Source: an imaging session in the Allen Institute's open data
# Deep visual cortex: a few cells keep answering a repeated picture while the surrounding tissue marks the change

A mouse watches the same photograph flash again and again, and earns water by noticing when it is swapped for another. The usual account of how visual cortex helps is that neurons tire of the repeated picture, so a new one stands out. In this recording from deep in primary visual cortex, that account fits the tissue as a whole better than it fits the most responsive cells.

Each picture recruited a small team of excitatory neurons that kept answering through long runs of repeats. A change enlarged their fluorescence response only modestly, and they answered it roughly 10 milliseconds later than a repeat. Around them, the response of the fine mesh of axons and dendrites doubled. Ten cells grew active when the screen stayed blank. Then, fifty minutes in, the mouse stopped running and gave up the task, and all of these signals weakened.

All measurements below come from one session in one mouse. Findings from other work and guesses about mechanism are marked as such.

## The circuit and the experiment

Primary visual cortex receives the eye's signals through the thalamus. Its deep excitatory cells combine that input with signals from the layers above, and many send the result on to other cortical areas and to the midbrain. The cells here lay 375 micrometres below the surface, a depth the Allen Institute uses to sample layer 5 (Millman and colleagues, 2020). Some could belong to lower layer 4, and their targets are unknown.

The mouse, a male of nearly four months, was head-fixed on a running disc and carried the calcium indicator GCaMP6f in its excitatory neurons. A two-photon microscope followed 147 cells, 31 times a second, in a patch about 0.4 millimetres across. It also recorded the neuropil, the mesh of labelled processes between cell bodies, which together with out-of-focus cells gives a pooled measure of nearby excitatory activity. Responses are given as percentage rises in fluorescence, with the neuropil's estimated contribution removed from the cells. A second measure, calcium events, counts and sizes only the sharp rises that suggest bursts of spikes.

Eight photographs were used. The mouse had learned the task on other pictures, and this was its third session with these. Each flash lasted 250 milliseconds and was followed by 500 milliseconds of grey. Occasionally a flash was omitted. Five minutes of steady grey came before and after the hour-long task, and ten showings of a 30-second film ended the session.

For fifty minutes the mouse worked, running at an average of 35 centimetres a second. It caught 141 of 183 changes (77%) and licked at 3 of 23 sham changes, though it also licked too early on 264 of 475 trials, postponing the change. On successful trials it began braking about 200 milliseconds after the new picture appeared, well before the lick at about 500. In the last eight minutes it sat still and caught only 5 of 45 changes. Results refer to the working period unless rest is named.

## Each picture has a small, scattered team

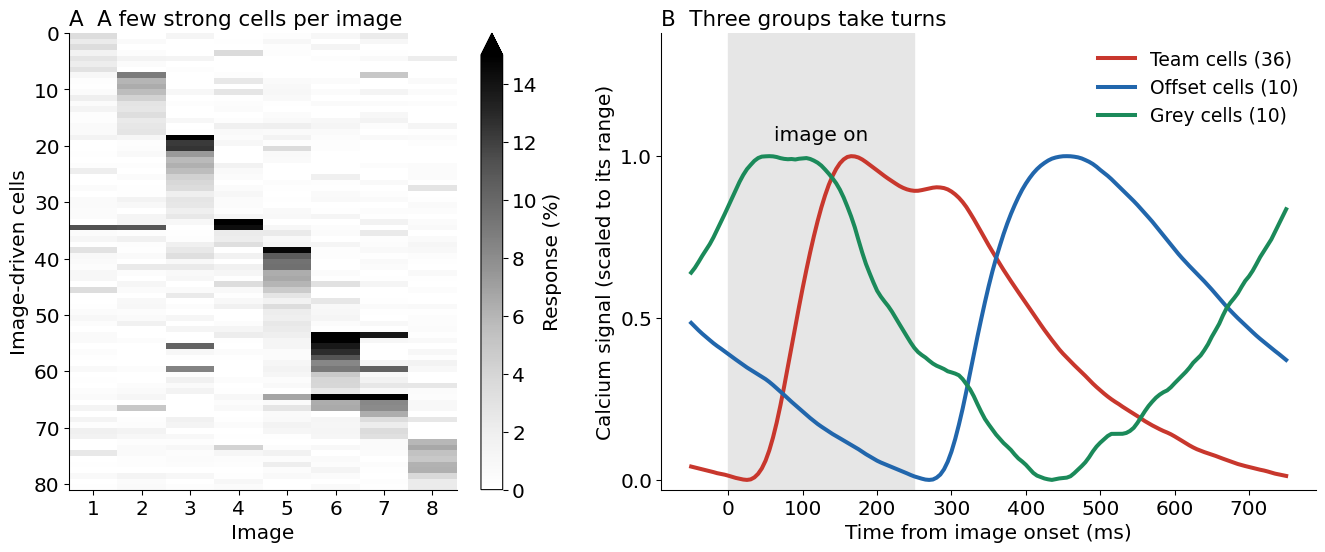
Of the 147 cells, 81 (55%) responded reliably and by at least 2% to repeats of some picture. None passed the same test when the flash times were scrambled. Two thirds of the responders passed for only one picture (panel A, sorted on one half of the trials and showing the other).

Large responses were rarer. Thirty-six cells exceeded 5%, and I call these team cells. A picture's team had between one and ten members, and 29 of the 36 belonged to a single team. A typical member's second-best picture evoked a quarter of its best response. The team cells alone identified the picture on 94.5% of single flashes held out for testing, against 97% for the whole population and 12.5% by chance. The remaining 111 cells together managed 76%. The pattern across the neuropil, which includes the teams' own branches, managed 93%.

Team-mates lay a median of 156 micrometres apart, no closer than other cells. The correlation between two cells' picture preferences was about zero whether they were 20 to 50 micrometres apart or more than 200. In the neuropil it fell from 0.68 to 0.37 over the same distances, partly because neighbouring samples overlap. One possibility is that neighbours sit in a shared field of inputs, each cell samples it differently, and the firing threshold lets only the best matches through.

Three groups of cells took turns within each cycle (panel B). Team cells reached half their peak at a median of 100 milliseconds, most between 85 and 110, in an order that held across separate trials. By 120 milliseconds the population already identified about 85% of flashes. Ten offset cells responded to a picture's disappearance, also with a delay of about 100 milliseconds; only one was also a team cell. Last came the grey cells, described below, which climbed through the later part of the blank. The similar onset and offset delays suggest that both are direct visual responses.

## A change doubles the neuropil response but adds much less to the teams

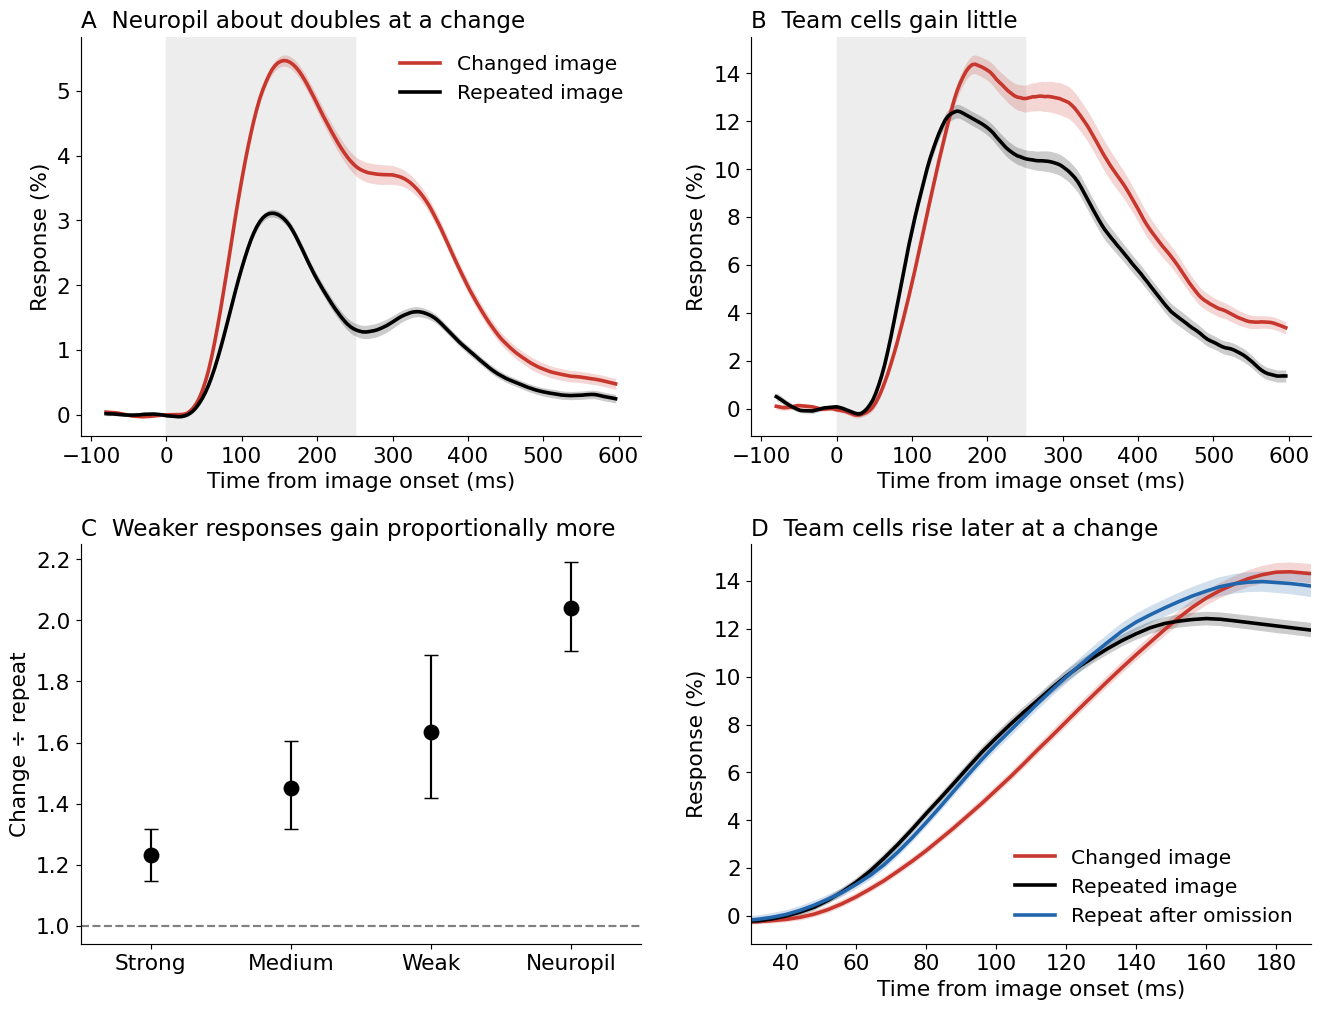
The neuropil response to a changed picture was 2.04 times its response to the same picture as a repeat (95% interval 1.90 to 2.19; panel A). The ratio was 1.95 at matched running speeds. The response dropped sharply on the next flash, but by then the mouse had usually stopped to drink, and responses were lower during stops. When it was running, the first four repeats still evoked about 1.5 times the late level, perhaps helped by arousal after the reward, and the excess faded by about the eighth. The longer pause created by an omission restored only about a quarter of the lost response. The tissue therefore acquired a trace of the picture over several exposures and kept most of it through 1.25 seconds of grey.

Team cells responded only 1.09 times as much to a change as to a repeat (panel B). They were still responding near full strength on the flash just before a change, typically the sixteenth repeat. On single flashes, the size of the neuropil response ranked a change above a repeat 92% of the time. The summed response of all cells did so 76% of the time, and the team response 54%, close to a coin toss.

Part of this contrast comes from how teams are defined, since choosing cells that answer repeats favours cells that do not tire. When responses were graded on changes and repeats equally, and then measured on separate trials, the ratio was 1.23 for strong responses, 1.45 for medium ones and 1.63 for weak ones (panel C). Calcium events, which emphasise large bursts, gave higher ratios in the same order: 2.0, 3.4 and 4.8. Strong cells therefore do adapt, by an amount that depends on the measure. On both measures, weak responses depend more on the picture being new.

Earlier work on this task found adaptation in layer 2/3 and showed that a model with depressing synapses reproduces much of the mice's behaviour (Hu and colleagues, 2021). Such synapses could produce the gradient seen here. A cell whose input far exceeds threshold would keep firing as the input weakens, while a marginal cell would drop out. A change would then briefly widen the active population around a stable core. The neuropil may also report more strongly adapting cells elsewhere, whose processes pass through this depth.

## The teams answer a new picture later than a repeated one

A fresh, unadapted input should bring a cell to threshold sooner. The team cells did the opposite (panel D above). Their average signal crossed a fixed level, a 6% rise, at 92 milliseconds for a repeat and 106 milliseconds for a change. The 14-millisecond lag had a 95% interval of 12 to 18. The change response overtook the repeat response only at about 150 milliseconds. Of the 46 pairings of a team cell with its picture, 37 were later at a change, and the average lag was positive for all eight pictures. The lag is shorter than one imaging frame but can be resolved over many flashes.

A late screen does not explain it, because the neuropil began to rise at almost the same time for changes and repeats, 60 and 58 milliseconds. Nor is it likely that leftover calcium sped up the indicator. After an omission, over half of the leftover signal had gone, yet the repeat was still early, at 94 milliseconds. The lag's size is less certain than its direction. It shrank to 10 milliseconds when cells were chosen without favouring repeats, to 8 when much less neuropil was subtracted, and to 4 when none was. It was not evident in the 45 changes during rest, when responses were slow for both kinds of flash.

One guess is that the large volley set off by a new picture also recruits fast inhibition, which briefly holds back even the best-matched cells. Repetition would weaken that inhibition and let the team start sooner. Another is that the preceding flash leaves the team's own connections primed. No inhibitory cells were recorded, so the session cannot decide between these.

## The change signal is present when the mouse misses

The neuropil response was 2.06 times the repeat level on the 141 hits and 1.98 times on the 42 misses. Twenty of those misses drew a lick within a second, just too late to count; on the other 22 the ratio was still 1.75. Neither the neuropil response nor the team response reliably separated hits from misses; they ranked a hit higher 56% and 53% of the time. Even at rest, when the mouse ignored nearly every change, the neuropil ratio was about 1.7, though with a wide interval of 1.25 to 2.5.

The extra activity is thus mainly a sensory consequence of the picture sequence, and it does not require a lick or a reward. Misses may have arisen downstream, or in parts of the visual field that this patch does not cover. A small link to choice could have gone undetected with so few misses.

## Cells that respond to an omission are cells that favour a blank screen

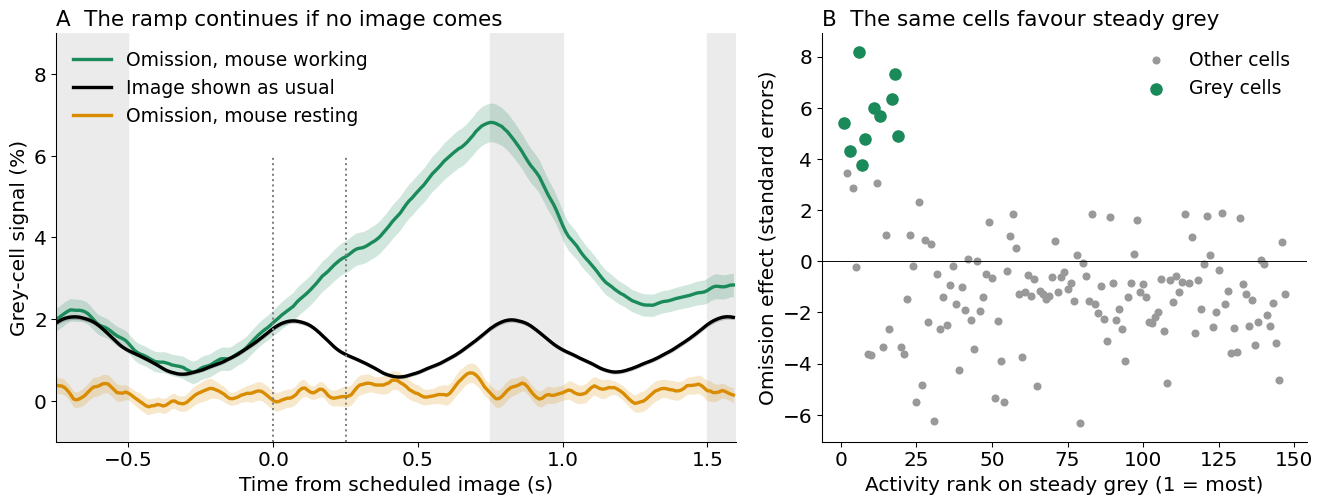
Ten cells (7%) became more active when a flash was omitted. Randomly chosen ordinary flashes never yielded more than one such cell. Their mean signal climbed to about 7% by the time the next picture arrived, against a peak of 2% in an ordinary cycle (panel A); one cell supplied a third of the rise. The neuropil showed no comparable rise.

This could be read as a signal of violated expectation, but two observations favour a simpler reading. First, the climb began about 300 milliseconds before the picture was due, as it did in ordinary gaps, and it passed the scheduled moment without a jump. It rose by 4.7 percentage points a second just before that moment and 5.9 just after. Second, all ten cells ranked among the 19 most active of the 147 during minutes of steady grey, when the mouse was running (panel B). That is why I call them grey cells.

They also needed an active animal. Their extra activity during an omission was 6.0% in the last ten working minutes and 0.1% across the 20 omissions at rest. When the mouse resumed running in front of the final grey screen, all ten became more active, while the summed activity of the other cells barely changed.

The group was not uniform. Four showed little climb in ordinary gaps and rose only in prolonged ones, so a timing signal in those cells is not excluded. Three were also team cells for a particular picture.

The probable mechanism is a steady drive linked to running or arousal, which most pictures suppress and which recovers during the blank. In upper layers, similar ramps are known in VIP interneurons, a class that inhibits other inhibitory cells. There they occurred with familiar pictures and were rare in excitatory cells (Garrett and colleagues, 2020). Whether VIP cells drive the deep excitatory minority seen here is unknown.

## Rest halves the teams and brings slow fluctuations

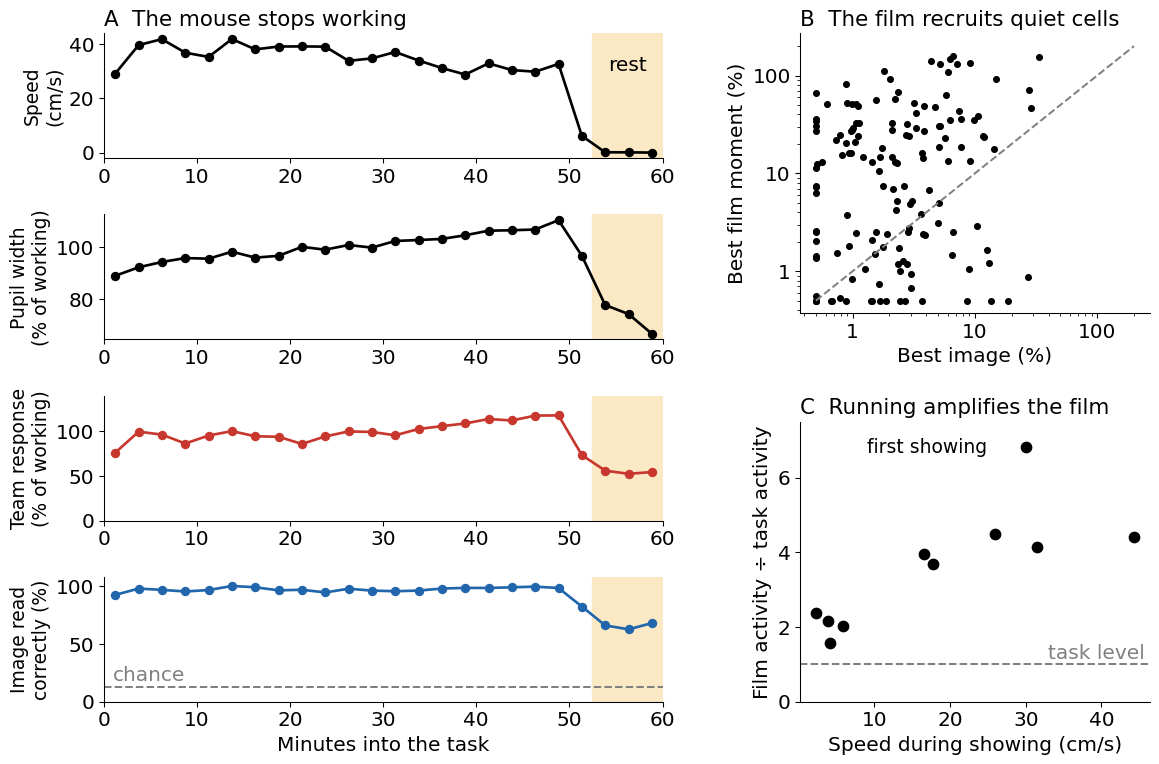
When the mouse quit, its pupil narrowed by 27% in width, and the circuit changed within a few minutes (panel A). Team responses fell to 53% of their working level. All 46 pairings of cell and picture were weaker than in the last ten working minutes. Offset responses fell to 22%, whereas the neuropil kept 74% of its response. Identification of the picture dropped from 97% to 64%. A readout fitted to the resting trials reached only 71%, so the code had become less reliable and had not simply been rearranged.

This single late episode mixes stillness, low arousal and probably satiety, but the loss largely followed the pupil. On 48 resting flashes when it briefly widened, team responses returned to about 90% of their working level although the mouse stayed still. During working pauses, mostly for drinking, the pupil stayed wide and they were 75% of their running level. Gaze did not account for the loss: with eye position matched, resting responses were still 54% of working ones. Baseline brightness hardly changed across the transition.

The resting tissue was far from silent. On the grey screen after the task, the neuropil fluctuated irregularly over a broad range of slow frequencies. Compared with the running that followed, power was 14 times higher at 1 to 2 cycles per second and 23 times higher at 3 to 4. Brain motion at those frequencies was smaller at rest, so it is an unlikely source. Electrical recordings show a possibly related 3 to 6 cycle rhythm in the visual cortex of awake, immobile mice (Senzai and colleagues, 2019). A plausible account is that falling arousal lets the thalamus and cortex slip into shared slow fluctuations, so that flashes less often push selective cells over threshold.

There was also a slower trend. Between the first and last ten working minutes, team responses grew by 27% while the neuropil response shrank by 24%. This might be a sharpening of the code with experience. However, the pupil widened and the tissue drifted over the same period, so the cause is open.

## The film wakes cells that the task left quiet

The sparse response to the photographs did not mean that the other cells were blind. The film drove 121 of the 147 cells (82%) in a pattern that recurred across showings, including 44 of the 60 cells with no clear onset or offset response in the task. Ninety cells exceeded 5% at their best film moment, compared with 37 for their best photograph, both judged on separate trials (panel B above). Much of that gap reflects the film's many more chances to suit a cell: with only eight random moments, about 50 passed. Calcium event activity averaged 3.6 times its task level.

Being a strong cell in the task said little about being a strong cell in the film: the rank correlation was 0.19. Five of the ten cells most responsive to photographs gave about 2% or less to the film. Team membership therefore seems to reflect a match between cell and picture more than a general excitability.

Running amplified the film response strongly (panel C). For identical moments of the film, event activity was 3.4 times higher when the mouse ran than when it stood, leaving aside the unusually strong first showing. With pupil size closely matched the factor was still 2.6. In the one running bout on the final grey screen, by contrast, cells outside the grey group gained little. For most of these neurons, locomotion appears to multiply visual drive. Upper layers may differ: in other work, running raised their excitatory activity almost as much on a grey screen as with patterns, and little in darkness (Pakan and colleagues, 2016).

## What this patch of cortex offers the rest of the brain

A neuron downstream of this circuit could learn different things according to how it listens. By selecting a few strong cells, it could usually tell which picture is present within about 120 milliseconds, even after many repeats. By pooling broadly, it would gain evidence that the picture had just changed. From the grey cells it could tell that the screen had gone blank while the animal was active. The session shows that these signals exist side by side at one depth and that all are weaker at rest. It does not show which of them the mouse used.

